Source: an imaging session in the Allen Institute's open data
# VIP interneurons warm up to moving dots, and split by area when the dots stop

Many visual neurons respond less when a stimulus keeps coming. The VIP interneurons of this mouse did the opposite. As fields of moving dots followed one another, their activity climbed for several seconds in three higher visual areas, and in one it doubled. Two seconds of near darkness set the climb back. Those dark gaps also divided the population: cells in primary visual cortex went quiet, while a subset in two anterior areas dipped and then grew steadily more active.

The mouse supplied a second surprise. With no task and no reward, it let the direction of the dots set its running speed. VIP cells are known for following running, yet in one area they responded most to the very direction that slowed the animal down.

## The circuit and the experiment

VIP cells, named for the vasoactive intestinal peptide they make, are inhibitory neurons concentrated in the upper cortical layers. Other work has established that they inhibit somatostatin (SST) interneurons, which in turn inhibit excitatory pyramidal cells. An active VIP cell therefore tends to release its neighbourhood from inhibition. SST cells inhibit VIP cells in return, so whichever group gains the advantage can hold the other down. Only VIP cells were visible here, and everything said below about their partners is inference.

A five-month-old female mouse, head-fixed on a running disc, watched a screen for 69 minutes. Its VIP cells carried the calcium indicator GCaMP6f. Four areas were imaged together: primary visual cortex (V1) and the anteromedial (AM), anterolateral (AL) and rostrolateral (RL) higher areas, each at about 160 and 270 µm deep. There were 123 distinct cell bodies with a clear signal: 31 in V1, 44 in AM, 28 in AL and 20 in RL.

The mouse saw small grating patches, then two minutes each of full-screen drifting gratings, a grey screen and a black screen. Then came 2,024 one-second presentations of bright moving dots on black, half a second apart. Most filled the screen, usually with a small central patch moving in a different direction. Coherence, the share of dots moving together, was 100%, 60% or occasionally zero. On a random fifth of trials only the patch appeared. It gave less than a tenth as much light as the full field, so each such trial left a nearly dark gap of two seconds between dot fields.

Activity is given as percent change in fluorescence (ΔF/F). A "rise" is the increase from just before a stimulus, in points on that scale. Front and back assume the usual placement of the screen before the right eye. Shaded bands and error bars in the figures are standard errors across trials or sequences.

## Dots lift the cells that gratings suppress

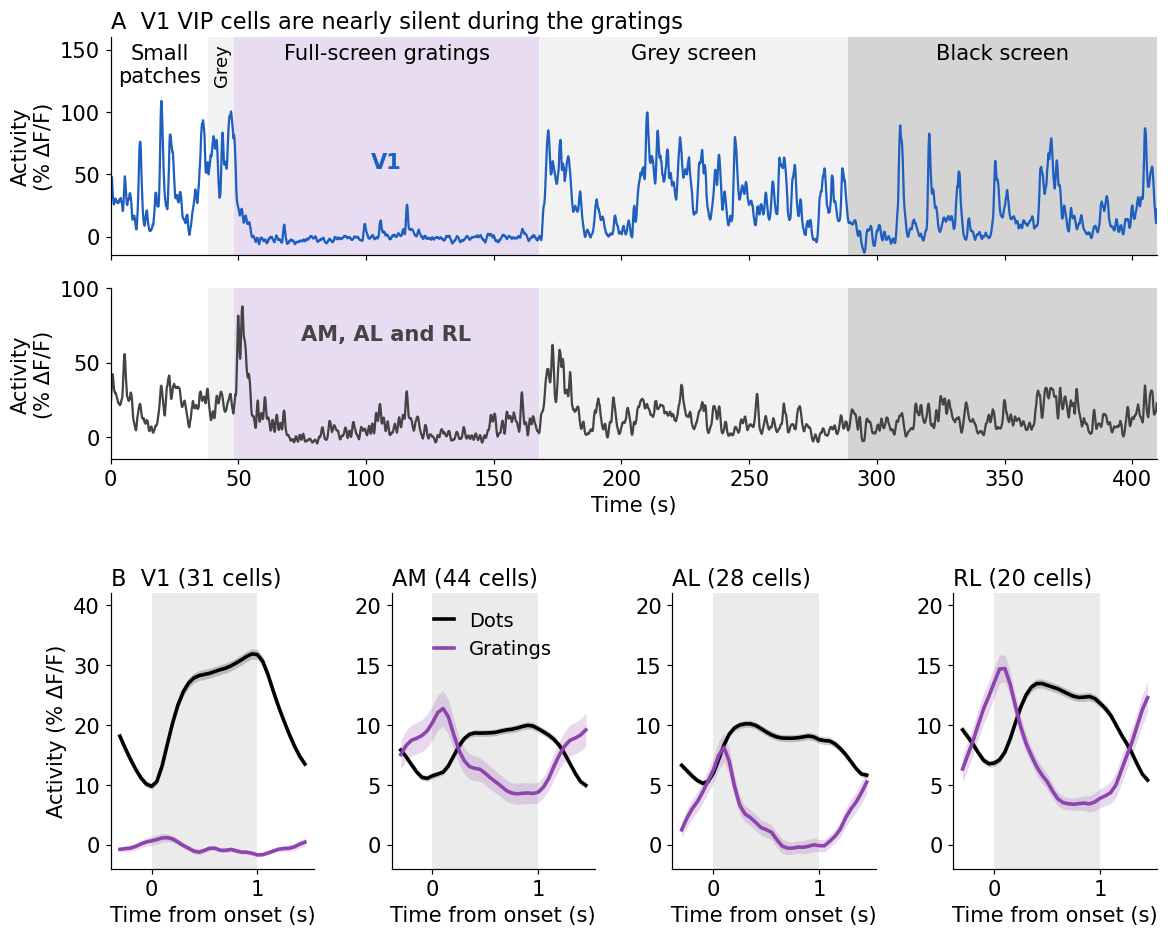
A dot field raised activity in 93 of the 123 cells and lowered it in three. V1 was by far the most strongly driven: 29 of its 31 cells responded, and the average rise was 18 points, against 4 to 6 in the higher areas. AL responses reached half their peak soonest, at about 0.12 s, compared with about 0.25 s elsewhere.

High-contrast gratings, shown at the same rhythm, gave no cell a sustained rise on average. V1 cells averaged about 0% during the gratings and 33% on the grey screen that followed, although the mouse ran about as little in both. They stayed down even in the half-second pauses. In the higher areas, 44 of 92 cells sprang back in each pause and were pushed down again by the next grating. This rebound was commoner in the deeper cells (22 of 32) than in the upper ones (22 of 60), mainly because of AM.

When the gratings ended for good, the mouse made a brief dash and then stood still, while all four areas surged from a mean of 8% to 46% for about ten seconds. The higher areas had also surged, during a burst of running, over the first few gratings, which the lower panels leave out. Both were single events, and arousal at a change of scene may have contributed.

Suppression by strong gratings is a known property of V1 VIP cells, which prefer faint ones (Millman et al., 2020). Gratings probably recruit SST cells so well that VIP cells lose the contest, whereas scattered dots leave room for excitation to show. Even so, dots were not simply excitatory. During the first ten minutes of dots, the median cell was 10% dimmer than it had been on the black screen, while inactive bright specks in the tissue were unchanged. Each response seems to ride on a lowered floor.

## Activity builds over an unbroken sequence

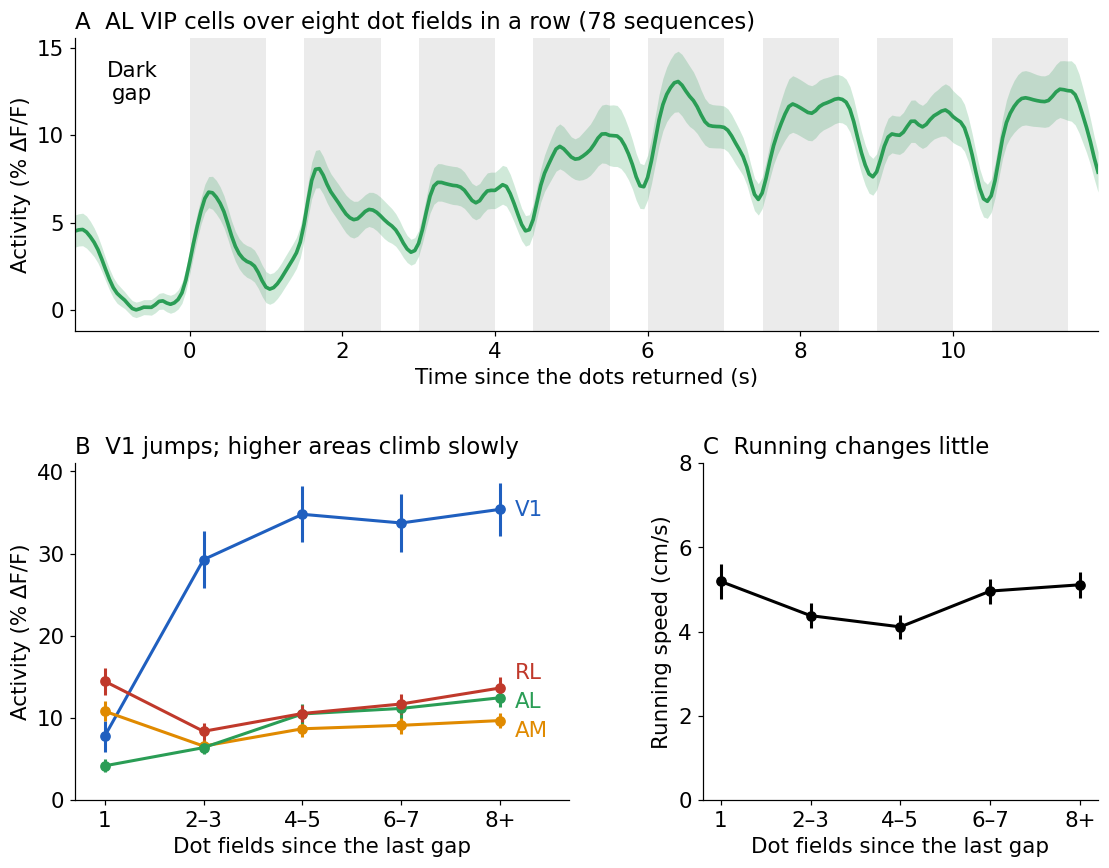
On 78 occasions, at least eight dot fields ran without a gap. Between the second or third field of these sequences and the eighth or later, mean activity grew from 6.4% to 12.5% in AL, from 7% to 10% in AM and from 8% to 14% in RL. AL showed the clearest time course, completing most of its climb in about six seconds. A single gap left its cells depressed for the next four presentations. In AM and RL the climb was a recovery from a dip, because activity left over from the gap made the first field as high as the eighth.

V1 recovered faster. Its cells jumped from 8% during the first field to 29% during the second and third, and their further drift to 35% was not reliable. Across all four areas, with running and dot direction allowed for, 54 cells climbed from the second field onward and none declined. Of these, 43 were in the higher areas.

The gaps fell at random, so slow drift cannot have produced this pattern, and it appeared in both halves of the dot block. Running increased only from 4.4 to 5.1 cm/s along a sequence, and the pupil became slightly smaller. The climb was about seven times larger in cell bodies than in the tissue around them.

Much of the growth lay in the level that cells held between stimuli, which nearly doubled in the higher areas. Each new rise also grew there, for example from 2.9 to 5.3 points in AL, so lingering calcium is not the whole explanation. In V1 the rise stayed at about 18 points.

Repeating the same direction did not tire the cells either. The mean rise was 9.3 points after a repeat and 7.4 after a change. That advantage came largely from one direction, so the safe conclusion is only that responses did not fade.

In V1, Heintz et al. (2022) found that VIP cells grow more active during ten seconds of continuous stimulation, while most SST cells weaken. The present cells show a similar build-up in three higher areas, carried across pauses and changes of direction. A plausible mechanism is inhibition that tires with use and recovers during a gap. The cause need not be cortical, however. The pupil was more than half again as wide after a gap, and the retina had been given time to regain sensitivity, so returning dots were effectively a stronger stimulus.

## Dark gaps pull the areas apart

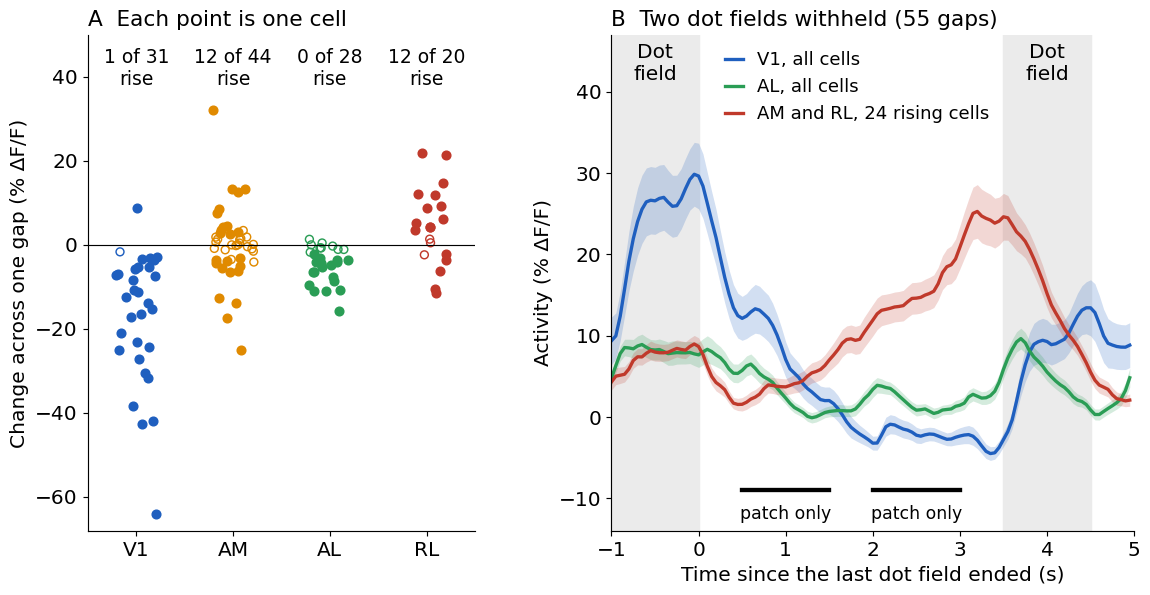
Every gap began like an ordinary pause, with activity falling in all four areas. The cells parted ways half a second in, when the next dot field failed to arrive. From that moment 29 of 31 V1 cells fell further, and the V1 mean dropped from 14% to just below baseline. In AL, 19 of 28 cells fell and none rose. Six RL cells and 14 AM cells also fell, but 12 of 20 in RL and 12 of 44 in AM ramped upward.

These 24 cells had dipped from 9% during the dots to 2%, and they climbed to 12% by the end of the gap. When two fields in a row were withheld, they reached 23%, well above their usual level during dots. The returning dots then brought them down within a second.

The division was a stable property of the cells. Of 26 that rose in one half of the gaps, 25 also rose in the other half. The central patch is an unlikely driver, because the ramp carried on after it vanished. Behaviour did matter: the mouse tended to slow during gaps, and the ramp was 16 points when it stood still but 6 when it kept running.

VIP cells are known to ramp when an expected, familiar image is omitted (Garrett et al., 2020), which invites the idea that they signal anticipation. Huang et al. (2026) argue that such ramps can instead be relaxation from the last stimulus. This session leans towards relaxation. The ramping cells were about a quarter dimmer early in the dot block than on the black screen, so in a gap they were heading back towards their level in darkness. Their ramp was also largest at first, shrinking from 18 points in the first quarter of the block to 6 in the last. An expectation learned during the session should have strengthened it, although fading fluorescence may explain part of the decline.

Two details show that recovery is not one simple process. Eighteen of the 24 ramping cells also rose to an ordinary dot field. And fewer than half rebounded between gratings, no greater a share than among their neighbours. One guess is that dots give these cells fast excitation together with slower inhibition, from a different source than the one gratings engage.

## The dots steer the mouse, but RL cells follow the dots

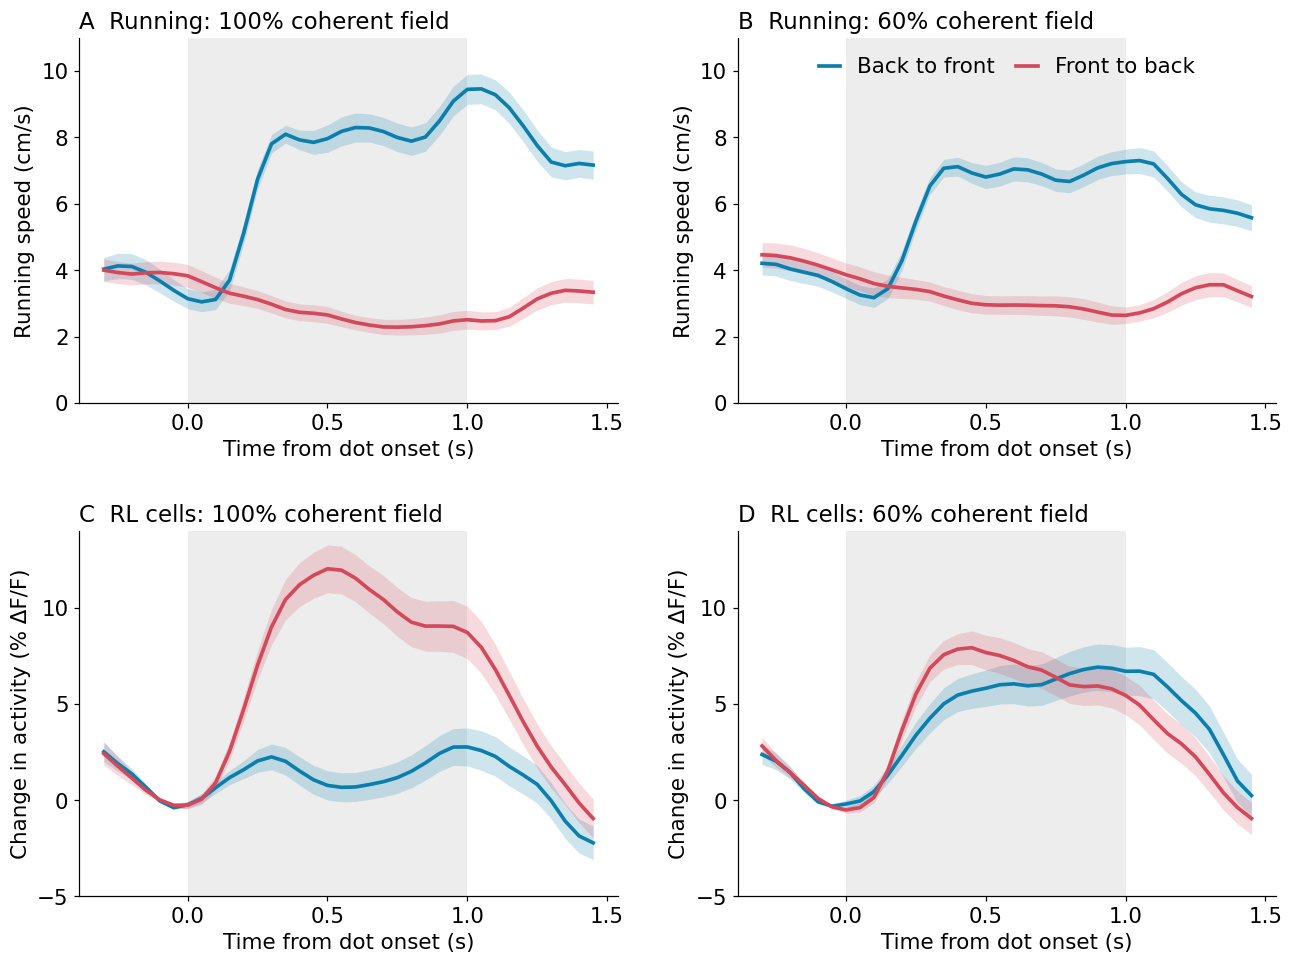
When a fully coherent field moved from back to front, the mouse ran at 8.0 cm/s. When it moved from front to back, the mouse ran at 2.6 cm/s. Speeds separated about 0.2 s after the dots appeared, and the effect lasted through all 50 minutes. The small patch alone had no detectable effect of this kind. This looks like a stabilising reflex: a scene sliding forward suggests that the body is slipping backward, and running would correct that.

RL cells preferred the direction that slowed the mouse. They rose by 10 points for fully coherent front-to-back motion and by 1.5 for the reverse. Thirteen of the 20 had this preference and at most one had the opposite. It remained among trials with similar running speeds, at 12.5 against 1.7 points.

Weaker motion separated the cells from the behaviour a second time. At 60% coherence the dots still steered the mouse, at 6.7 against 3.0 cm/s, but the shared RL preference almost vanished, at 6.6 against 5.8 points. The RL bias is therefore not a mere echo of the reflex, and it seems unlikely to be what drives it.

AL leaned the same way as RL, by ten cells to two, while AM held cells preferring each horizontal direction. So did V1, but on most trials the central patch was moving another way, close to where the V1 cells looked. In fully coherent fields without a patch, V1 too favoured motion towards the back, by 22 points to 12 with the diagonals included. Direction influenced 88 cells in all, yet it explained only about 1% of the trial-to-trial variation in the typical cell.

Millman et al. found a strong front-to-back bias in V1 VIP cells, using faint gratings. With dots in this mouse, that bias extended beyond V1 and was most consistent in RL. Front-to-back flow is what a running animal normally sees, so these cells could lift inhibition when the scene moves as it should during forward travel. That function is a guess.

## Orderly motion is a weaker drive in V1 and RL

Coherent motion evokes responses throughout mouse visual cortex (Sit and Goard, 2020), but many VIP cells responded better without it. Averaged over directions, V1 cells rose by 29 points for fields of randomly moving dots, 23 at 60% coherence and 15 at full coherence. RL cells rose by 10, 5.5 and 1.6. The fields were equally bright, and the trend survived allowance for running. Thus the direction preference in RL arose largely because full coherence removed the response to other directions.

Breaking a fully coherent field with a patch that moved another way increased the rise from 0.4 to 5.0 points in RL, and from 2.7 to 5.1 in AM. AM differed from the other areas here: with the patch present, 27 of its 44 cells preferred full to partial coherence. The effect of adding the patch rests on only 88 unbroken fields, so a specific signal for conflicting motion remains tentative.

The V1 population did not respond more when the patch was added, but it was sensitive to what the patch did. Patch direction affected 17 of 31 V1 cells and only two of the 92 cells elsewhere. Motion upward and forward gave half the response of downward motion. Yet the patch alone raised only two V1 cells.

One possible explanation is that uniform motion over a wide region is especially good at recruiting inhibition, as a grating is. Disorder would weaken that inhibition and let VIP cells respond.

## Single cells have places that excite and places that suppress

The small gratings showed that 106 of the 123 cells were sensitive to where a stimulus fell. Seventy-two had a zone that raised activity, 34 had a zone that lowered it relative to the typical location, and 21 had both. The paired arrangement was commonest in AL (9 of 28 cells) and rare in V1 (1 of 31). AL maps were also the most repeatable, correlating at 0.77 between the first and second halves of mapping, against less than 0.4 in V1.

This reverses the ranking for dots, which drove V1 best. AL cells that looked weakly visual under a full field had strong spatial preferences, perhaps because a large stimulus covers both kinds of zone and their effects cancel. Position also offers a reason why the patch's direction mattered mainly to V1. Its excitatory zones mostly lay near the middle of the screen, while 11 of the 14 in RL lay at the front edge of the mapped region.

Only one cell responded to nothing shown. Silent VIP cells would have been missed, so this describes the active population only.

## Running scales the response in every area

During the dots, 96 cells were more active when the mouse ran and 11 were less active. Six of those 11 were in RL. Because the dots themselves steered the mouse, its speed just before they appeared gives the fairest comparison. In V1, the rise to a dot field tripled, from 8 points when the mouse had been nearly still to 26 when it had been running faster than 6 cm/s. The higher areas scaled in similar proportion, from 2 to 5 points in AM, 2 to 6 in AL and 3 to 8 in RL.

The link to running varied with what was on the screen. The typical V1 cell correlated with speed at about 0.35 during dots and in darkness, at about 0.1 on the grey screen, and not at all once the gratings had silenced it. Dipoppa et al. (2018) likewise found that the effect of running on VIP cells depends on the stimulus. Strong visual inhibition may override the drive that accompanies movement, though the grating, grey and black periods were brief and held little running.

Each area also fluctuated partly on its own. After stimulus and behaviour were accounted for, pairs of cells correlated at 0.32 within V1 and about 0.2 within each higher area, but at only 0.09 to 0.15 between areas. Shared local input is the probable source, although shared optical background could contribute.

## What this suggests

In this mouse, VIP activity reflected the last several seconds of vision, the orderliness of the motion and the area in which a cell lay, as well as running. One working explanation covers much of it: large, regular or freshly returned stimuli recruit inhibition onto VIP cells, and that inhibition weakens with time or disorder. If so, VIP cells would gradually release pyramidal cells during continued stimulation, offsetting their adaptation.

That explanation is untested. The evidence comes from one animal and one small region of each area, and the regions looked at different parts of the screen, so some differences between areas may be differences of viewpoint. Recording SST cells through the same sequence, with brightness held constant across the gaps, would show whether they fall as VIP cells climb.

